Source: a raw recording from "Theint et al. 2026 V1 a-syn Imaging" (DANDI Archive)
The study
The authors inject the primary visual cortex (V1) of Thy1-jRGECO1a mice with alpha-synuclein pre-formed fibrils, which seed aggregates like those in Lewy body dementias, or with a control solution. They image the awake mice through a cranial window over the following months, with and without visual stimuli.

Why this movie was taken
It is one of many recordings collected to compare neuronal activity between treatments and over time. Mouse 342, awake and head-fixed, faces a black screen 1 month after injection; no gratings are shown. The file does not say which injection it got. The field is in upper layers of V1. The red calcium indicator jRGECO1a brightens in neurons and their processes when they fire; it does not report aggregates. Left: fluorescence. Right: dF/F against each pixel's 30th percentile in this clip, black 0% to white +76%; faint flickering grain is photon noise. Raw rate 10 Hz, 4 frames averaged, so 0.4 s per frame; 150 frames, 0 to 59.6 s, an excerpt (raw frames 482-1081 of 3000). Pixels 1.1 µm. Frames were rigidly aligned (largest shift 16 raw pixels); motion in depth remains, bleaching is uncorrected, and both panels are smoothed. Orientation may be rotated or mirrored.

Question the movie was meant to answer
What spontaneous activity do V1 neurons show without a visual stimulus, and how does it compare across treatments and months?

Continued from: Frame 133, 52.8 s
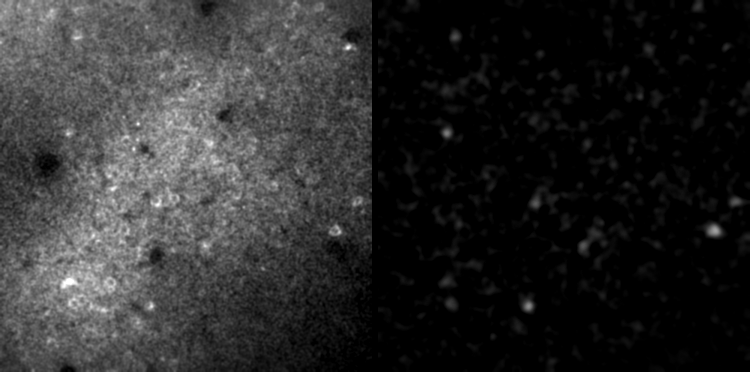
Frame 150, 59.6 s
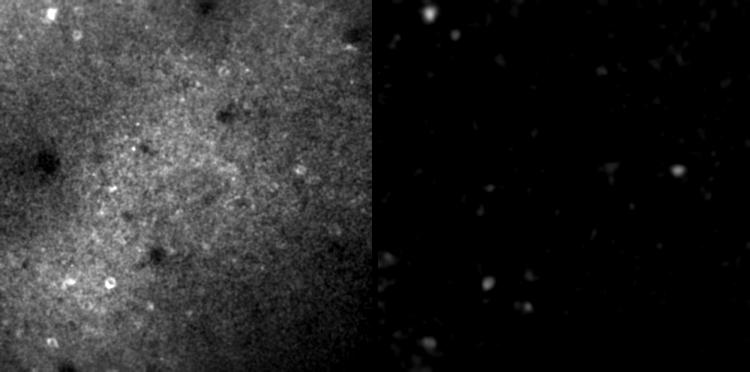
The labelled population recovers briefly, then ends the clip in its deepest trough, with only a few neurons active. Neuropil is back near its typical level by 54.0 s, mainly in the upper and central field, before many somata stand out, perhaps from shared input. Activity then passes between cells: two somata at 54.8 s, a lower and an upper one at 55.2 s, then a central soma and the field's-edge soma at 56.0 s. The edge soma dims at 56.8 s, recovers to a moderate level from 57.2 to 58.0 s, and is near baseline by 58.4 s, most simply two episodes of firing.

From 58.4 s neuropil is below baseline almost everywhere, reaching about 15% down at 59.2 s. Two lower somata still burst together at 58.8 s. The point beside the small vessel is sharp at 59.6 s, as in several earlier troughs, so a change of depth is unlikely. Reduced shared input is the best explanation, while uncorrected bleaching, at most a few percent over the minute, may deepen this late one.

At 59.6 s a soma beside the upper-corner one is strongly bright, though it is not the cell active at 45 s. A lower ring, dim at 52.8 s, now outshines its darker surroundings, probably through spiking. Treatment effects cannot be judged from this clip.

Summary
Upper-layer V1 neurons remain active without a visual stimulus, driven by recurrent, long-range and arousal-related input. Spikes admit calcium, jRGECO1a brightens, and the signal fades as calcium is cleared. Here firing was sparse, with brief bursts passing between small, changing sets of neurons. The best-supported events rose or decayed in place while nearby detail stayed sharp: a lower cell at 10.4–11.6 s, a neuron between the large vessel and the centre at 19.2–20.4 s, a neuron right of centre fading at 30.8–31.2 s, and two neurons rising together at 36.0–36.8 s. Two wider events, at 36.0 s (about fourteen sources, neuropil up 9%) and 50.8–51.2 s, came in a steady plane and probably reflect shared input. Others, at 12.8, 28.8 and 42.0 s, came as the tissue shifted and are less certain. Neuropil fell by 9–15% at 18.8, 32.4, 39.2, 45.6, 49.2 and 59.2 s with fine detail unchanged, which favours reduced shared input over depth shifts. The brain moved at 12.0 and 44.4 s, smearing cells into parallel streaks, and was also displaced around 7.6–10, 29.2 and 40.4–42.8 s. Neuropil brightened about 10% at 12.0 and 44.4 s, but both rises faded as the blur cleared, so they are weak evidence for arousal.

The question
The movie answers this partly. It shows that spontaneous activity here is sparse and staggered, with strong transients in single somata over a mostly quiet population (16.8, 36.8 and 58.8 s), occasional wider events, and neuropil that rises and falls together across the field. It does not give reliable firing rates, synchrony or active-cell counts: 0.4 s averaging blends spikes, displacement adds and removes cells, and each pixel's baseline comes from this one minute. The comparison across treatments and months is not answered at all, because this is one mouse, one time point and an unknown injection. It would need many mice per treatment, imaged repeatedly, with motion-affected frames excluded.

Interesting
1. Repeated troughs. Neuropil falls 9–15% across the field, sometimes for one 0.4 s frame, while steady bright points keep 0.98 of their usual contrast; in displaced frames they keep only half. This argues against depth shifts and against a uniform loss of light. A second mouse, with almost no tissue motion, shows drops of similar size, though its points dim slightly too. Blood-related dimming is usually near 1% in such imaging (PMC12119086), and neuropil is known to vary coherently over at least 200 µm (PMC5519560). My confidence in a neural cause is moderate. Imaging a calcium-insensitive fluorophore alongside local field potential would test it.

2. Groups that return around movement. One group is bright at 28.8 and 41.2–41.6 s, and partly at 6.0 s; another, led by the neuron right of centre, at 12.8–13.6, 29.6–30.0 and 42.0–42.4 s. The second follows the first within about 0.8 s in two of these episodes. They may lie at depths the tissue passes through, or be ensembles recruited by movement. I am confident that the groups recur, but unsure why. In darkness most layer 2/3 excitatory neurons respond little to running (PMC5030095), which leans towards depth. Volumetric imaging with running recorded would decide.

3. Steady bright points. Points beside the small vessel recur in fluorescence (0.0, 30.0 and 59.6 s) with little dF/F. They could be cut neurites, lipofuscin or indicator in lysosomes, which accumulates in Thy1-jRGECO1a mice (PMC6181368) and stays bright but unresponsive (PMC4846379). My confidence in any one source is low. Spectral imaging and LAMP1 staining, compared across treatments, could identify them.

